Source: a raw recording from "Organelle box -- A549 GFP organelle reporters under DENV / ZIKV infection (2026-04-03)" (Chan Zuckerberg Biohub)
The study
Live A549 human lung adenocarcinoma cells, each well carrying one GFP-tagged organelle marker, are filmed in 3D on a spinning-disk confocal under four conditions: two uninfected replicate wells, one Dengue-virus-infected well and one Zika-virus-infected well.

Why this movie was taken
It is one field of an uninfected control well (A6), one of 17 uninfected fields with this marker, for comparison with nine Dengue and nine Zika fields. Collection was systematic; the field was not chosen for an event. Left panel: GFP-tagged MAP1LC3B, a marker for autophagosomes, as a maximum projection that may not span the full cell depth, reduced in size and shown with gamma 0.7; the brightest parts can saturate. Right panel: label-free phase of the same field, one plane, reconstructed from brightfield. Scale 0.352 µm per pixel. Only 4 frames, at 0, 6, 12 and 18 h after the first frame, so cells can move, divide or detach unseen between frames. No virus was added to this well. Display contrast is fixed across movies; bleaching, drift and focus are uncorrected. Fields of one well may overlap and are not independent replicates.

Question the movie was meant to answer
Without virus, how do the GFP-MAP1LC3B signal, its distribution within cells, and cell shape and number compare across the four time points?

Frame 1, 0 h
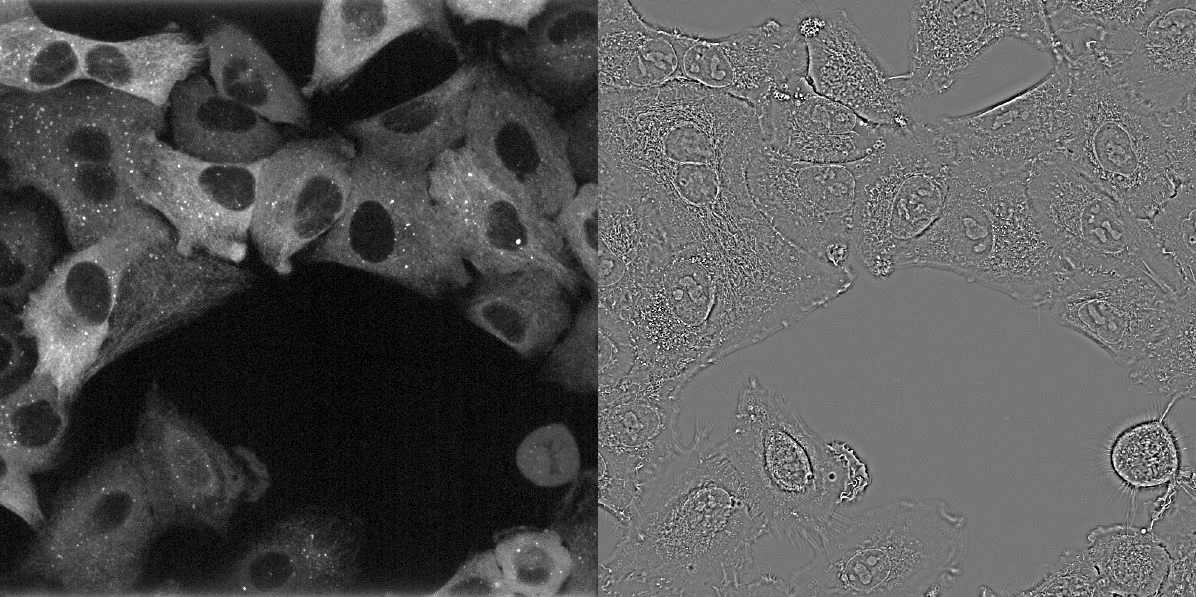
These A549 lung adenocarcinoma cells carry GFP-tagged LC3B, which reports on autophagy, the pathway that wraps cytoplasm in double membranes and delivers it to lysosomes. In other work, soluble LC3-I is spread through the cell, and its lipid-linked form, LC3-II, concentrates on autophagosomes as puncta. Puncta number reflects both formation and clearance, so a count alone does not measure flux. This virus-free well sets the baseline for Dengue and Zika, flaviviruses known to remodel host membranes and engage autophagy.

At the start, most LC3B is diffuse in the cytoplasm and lower in the nuclei, with small scattered puncta, numerous in some cells and scarce in others. This fits modest basal autophagy, though some puncta could be tag aggregates. Total signal also differs between neighbours, probably through unequal reporter expression or cell thickness. In a thin lamella bordering the gap, LC3B looks fibrous, perhaps from association with the cytoskeleton.

The cells form a flat, incomplete sheet around open substrate, with broad lamellae and a few knobby protrusions at its edge. Two nuclei share what appears to be one cytoplasm in some cells. One cell has rounded up on fine retraction fibres and is almost certainly in metaphase: its nuclear outline is gone, and LC3B fills the cell except for a straight central band about 12 µm long, where side-on chromosomes on the metaphase plate would exclude it. It holds few clear puncta, as reported for mitotic cells in other work, where LC3 puncta are a poor guide to autophagy (PMC7138195).

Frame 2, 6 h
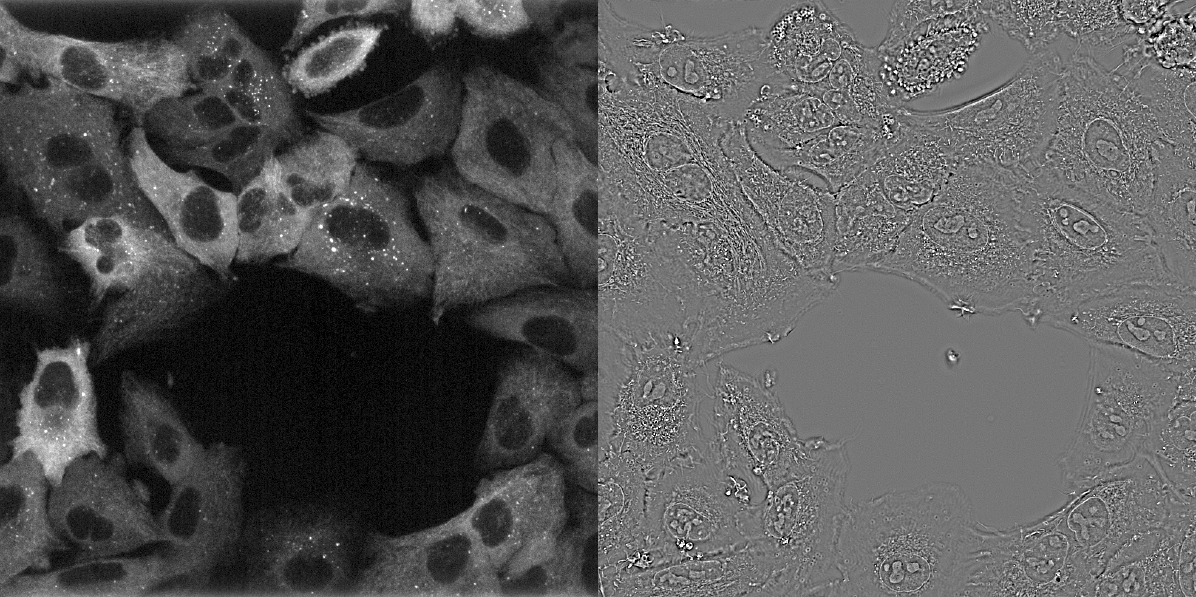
The uninfected sheet spreads into open substrate, shrinking the main gap from about 9,400 to 6,900 µm², with about half of the newly covered area on the lower right, around where the metaphase cell sat. Flat, interphase-looking cells with thin, smooth lamellae now occupy that area, and no rounded cell remains. This fits mitotic exit and respreading, but with a 6 h gap its daughters cannot be traced.

Autophagy stays uneven between cells. LC3B is still mainly cytoplasmic, but puncta rise in two places. A cell at the upper gap margin has larger, brighter puncta around its nucleus, and farther up, a dim group of cells has gained clusters of smaller puncta beside its nuclei. The group's diffuse LC3B has not risen, so stronger reporter expression alone explains this poorly. More autophagosome formation, slower clearance or tag aggregation could; across the field, puncta per cell area hardly change. Fibrous LC3B persists in the gap-edge lamella, so that pattern is not a passing one.

The dim group stands where two cells with one oval and one lobed nucleus were at 0 h, and now shows at least five nuclear profiles, so division is likely, though not seen. Lobed or multiple nuclei in other cells may come from faulty earlier divisions, though overlap could mimic this. Near the upper edge, a cell has contracted into a narrow, brighter body studded with small surface blebs that contain LC3B. Its nucleus is still outlined, so it is not in metaphase; cortical contraction probably concentrated LC3B in a thicker body.

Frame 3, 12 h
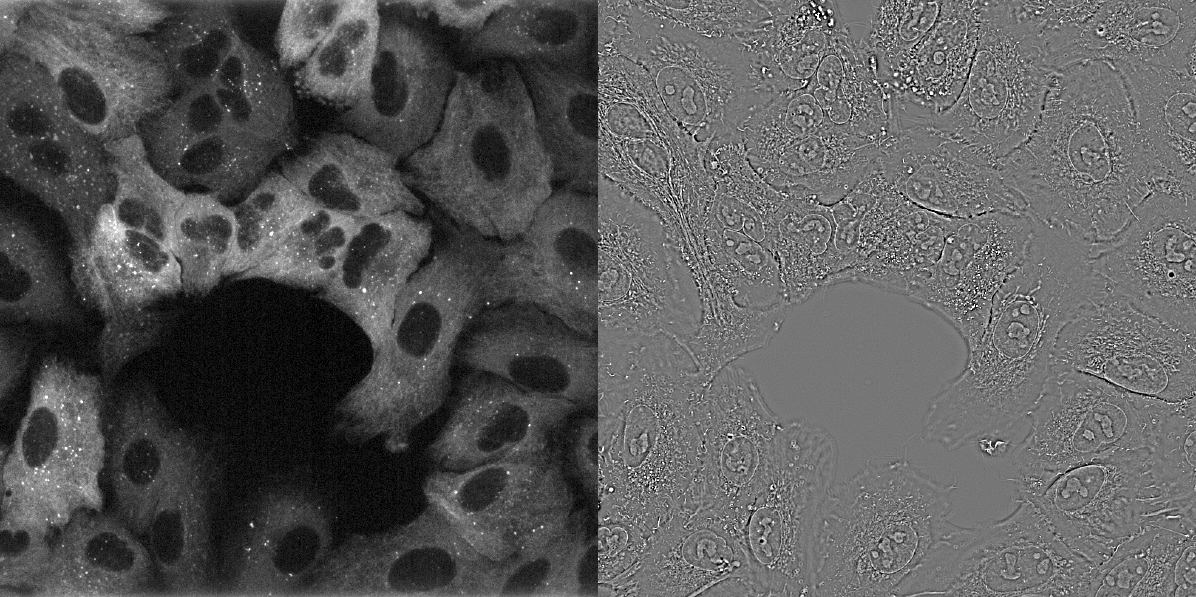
The uninfected cells are closing the gap by migrating and spreading, mainly from the right and upper right; its area falls from about 6,900 to 3,800 µm². At its right border, one cell extends a broad lamella with a ruffled tip; cells below also advance thin sheets, which are clearer in phase because they contain little LC3B. The upper margin is smooth and concave, probably held under actomyosin tension.

Autophagy shows no sheet-wide rise. LC3B remains mostly cytoplasmic, and no cell bordering the gap now has the full perinuclear ring of large puncta seen at 6 h. That cell may have cleared or dispersed them, but neighbours have rearranged too much to follow it with confidence. Puncta remain concentrated in particular cells: a bright cell at the left end of the upper margin holds a dense patch beside its nucleus, one toward the right end has a few large puncta, and the dim group farther up keeps smaller clusters. Brighter cells now line the upper margin, probably because strong expressers moved there rather than because LC3B was induced.

Where the contracted, blebbing cell lay, two flatter bright cells now meet at a clear border, and blebs remain only along one edge. This favours respreading over death or detachment; division remains unproven. Multilobed or multiple nuclei persist, making chance overlap a less likely explanation.

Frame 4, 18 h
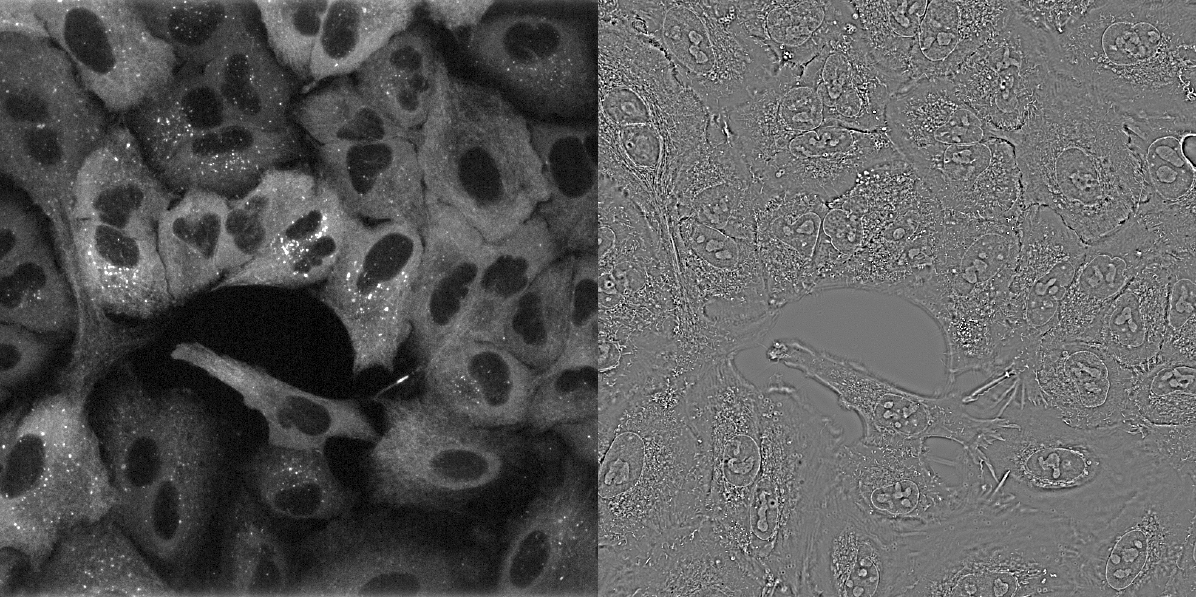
The uninfected cells now concentrate bright LC3B puncta in a subset of cells, without any virus. Along the upper gap margin, a cell with multiple or lobed nuclei and its right-hand neighbour hold dense, large perinuclear puncta, where cells in that area had smaller puncta and only a few large ones at 12 h. At the left end, a binucleate-looking cell has a patch like the one there at 12 h, now with more bright puncta, and the group farther up has denser clusters too. Across the field the brightest puncta rise by about half per cell area, while total puncta and mean LC3B do not. Most cells stay diffuse, so bulk medium depletion alone explains this poorly. More autophagosome formation, slower lysosomal clearance or tag aggregation all remain possible.

The gap is shrinking by uneven migration: an elongated cell with little punctate LC3B now stretches across it, leaving about 1,200 µm² open above and small pockets around it. Straight fibres fan out behind this cell, over ground the broad right-hand lamella covered at 12 h. They are probably retraction fibres, and the lamella's cell either withdrew or became the elongated cell; the frames cannot tell which. LC3B also marks a bright segment on a thin strand there, perhaps cytoplasm trapped in a tether. The upper margin remains smooth and taut.

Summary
LC3B spreads through the cytoplasm in its soluble form and, in other work, concentrates on autophagosomes once lipid-linked. Puncta therefore reflect the balance between autophagosome formation and lysosomal clearance. In these uninfected A549 cells, LC3B was mostly cytoplasmic, with lower nuclear signal and scattered puncta, at 0 h. At 6 h, one cell at the upper gap margin had larger perinuclear puncta, and a dim group farther up had gained small clusters. At 12 h the ring was gone, but a dense patch lay in a cell at the left end of that margin. By 18 h, several cells along and above the margin had dense puncta, while most others stayed diffuse, so autophagosome turnover probably differs between cells.

Meanwhile, the cells narrowed the main gap by spreading and migrating, from about 9,400 µm² at 0 h to 6,900, 3,800 and finally 1,200 µm², plus small pockets. A rounded cell at 0 h carried a metaphase plate, seen as a band without LC3B; flat cells lay there by 6 h, which fits completed mitosis, though daughters were not traced. At 18 h an elongated cell crossed the smaller gap, with probable retraction fibres behind it, where a broad lamella had stood at 12 h. Binucleate and lobed nuclei were present at 0 h and more conspicuous from 6 h.

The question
The movie answers this for one field. Mean LC3B signal within cells stayed within about 6% across the four frames, so its distribution changed more than its amount. Moderately bright puncta stayed at about 4 to 5 per 1,000 µm² of cell area, while the brightest were steady at about 1.5 to 1.7 until 12 h and rose to 2.4 at 18 h, in a minority of cells. Most cells stayed flat; the metaphase cell at 0 h, a contracted, blebbing cell at 6 h and the elongated cell at 18 h are exceptions. Visible nuclear profiles rose from roughly 26 to 42, but division and immigration cannot be separated, and multilobed nuclei make cell counts uncertain. Bleaching and focus are uncorrected, and one field cannot define the uninfected baseline or reveal flux. Other uninfected fields, including one from the second well, also contain lobed nuclei and some puncta-rich cells.

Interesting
1. Several puncta-rich cells have lobed or multiple nuclei: the dim group from 6 h and the richest cell at 18 h. Failed division or reporter stress might link the two traits. The nuclear shapes are fairly certain, but the link is weak: such nuclei are common here, many such cells have few puncta, and the ringed cell at 6 h appears to have one nucleus. DNA and membrane staining, frequent imaging and untagged parental cells would test it.

2. At 18 h, the most puncta-rich cell also looks coarsely granular in phase, so its vesicle compartment may have expanded. I am moderately sure of the overlap. The blebbing cell at 6 h is no counterexample, because its coarse texture came largely from surface blebs. Lysosome and lipid-droplet dyes, bafilomycin and a lipidation-defective LC3B mutant would separate slow clearance, new formation and aggregation.

3. Fibrous LC3B in the lamella at 0 and 6 h, and faint streaks along the narrow cell band there at 18 h, could reflect cytoskeletal association, perhaps with microtubules. At 18 h the streaks run along filament bundles visible in phase. The texture is clear at 0 h, its cause uncertain. Tubulin and actin co-imaging, a GFP-only control and nocodazole would test it.

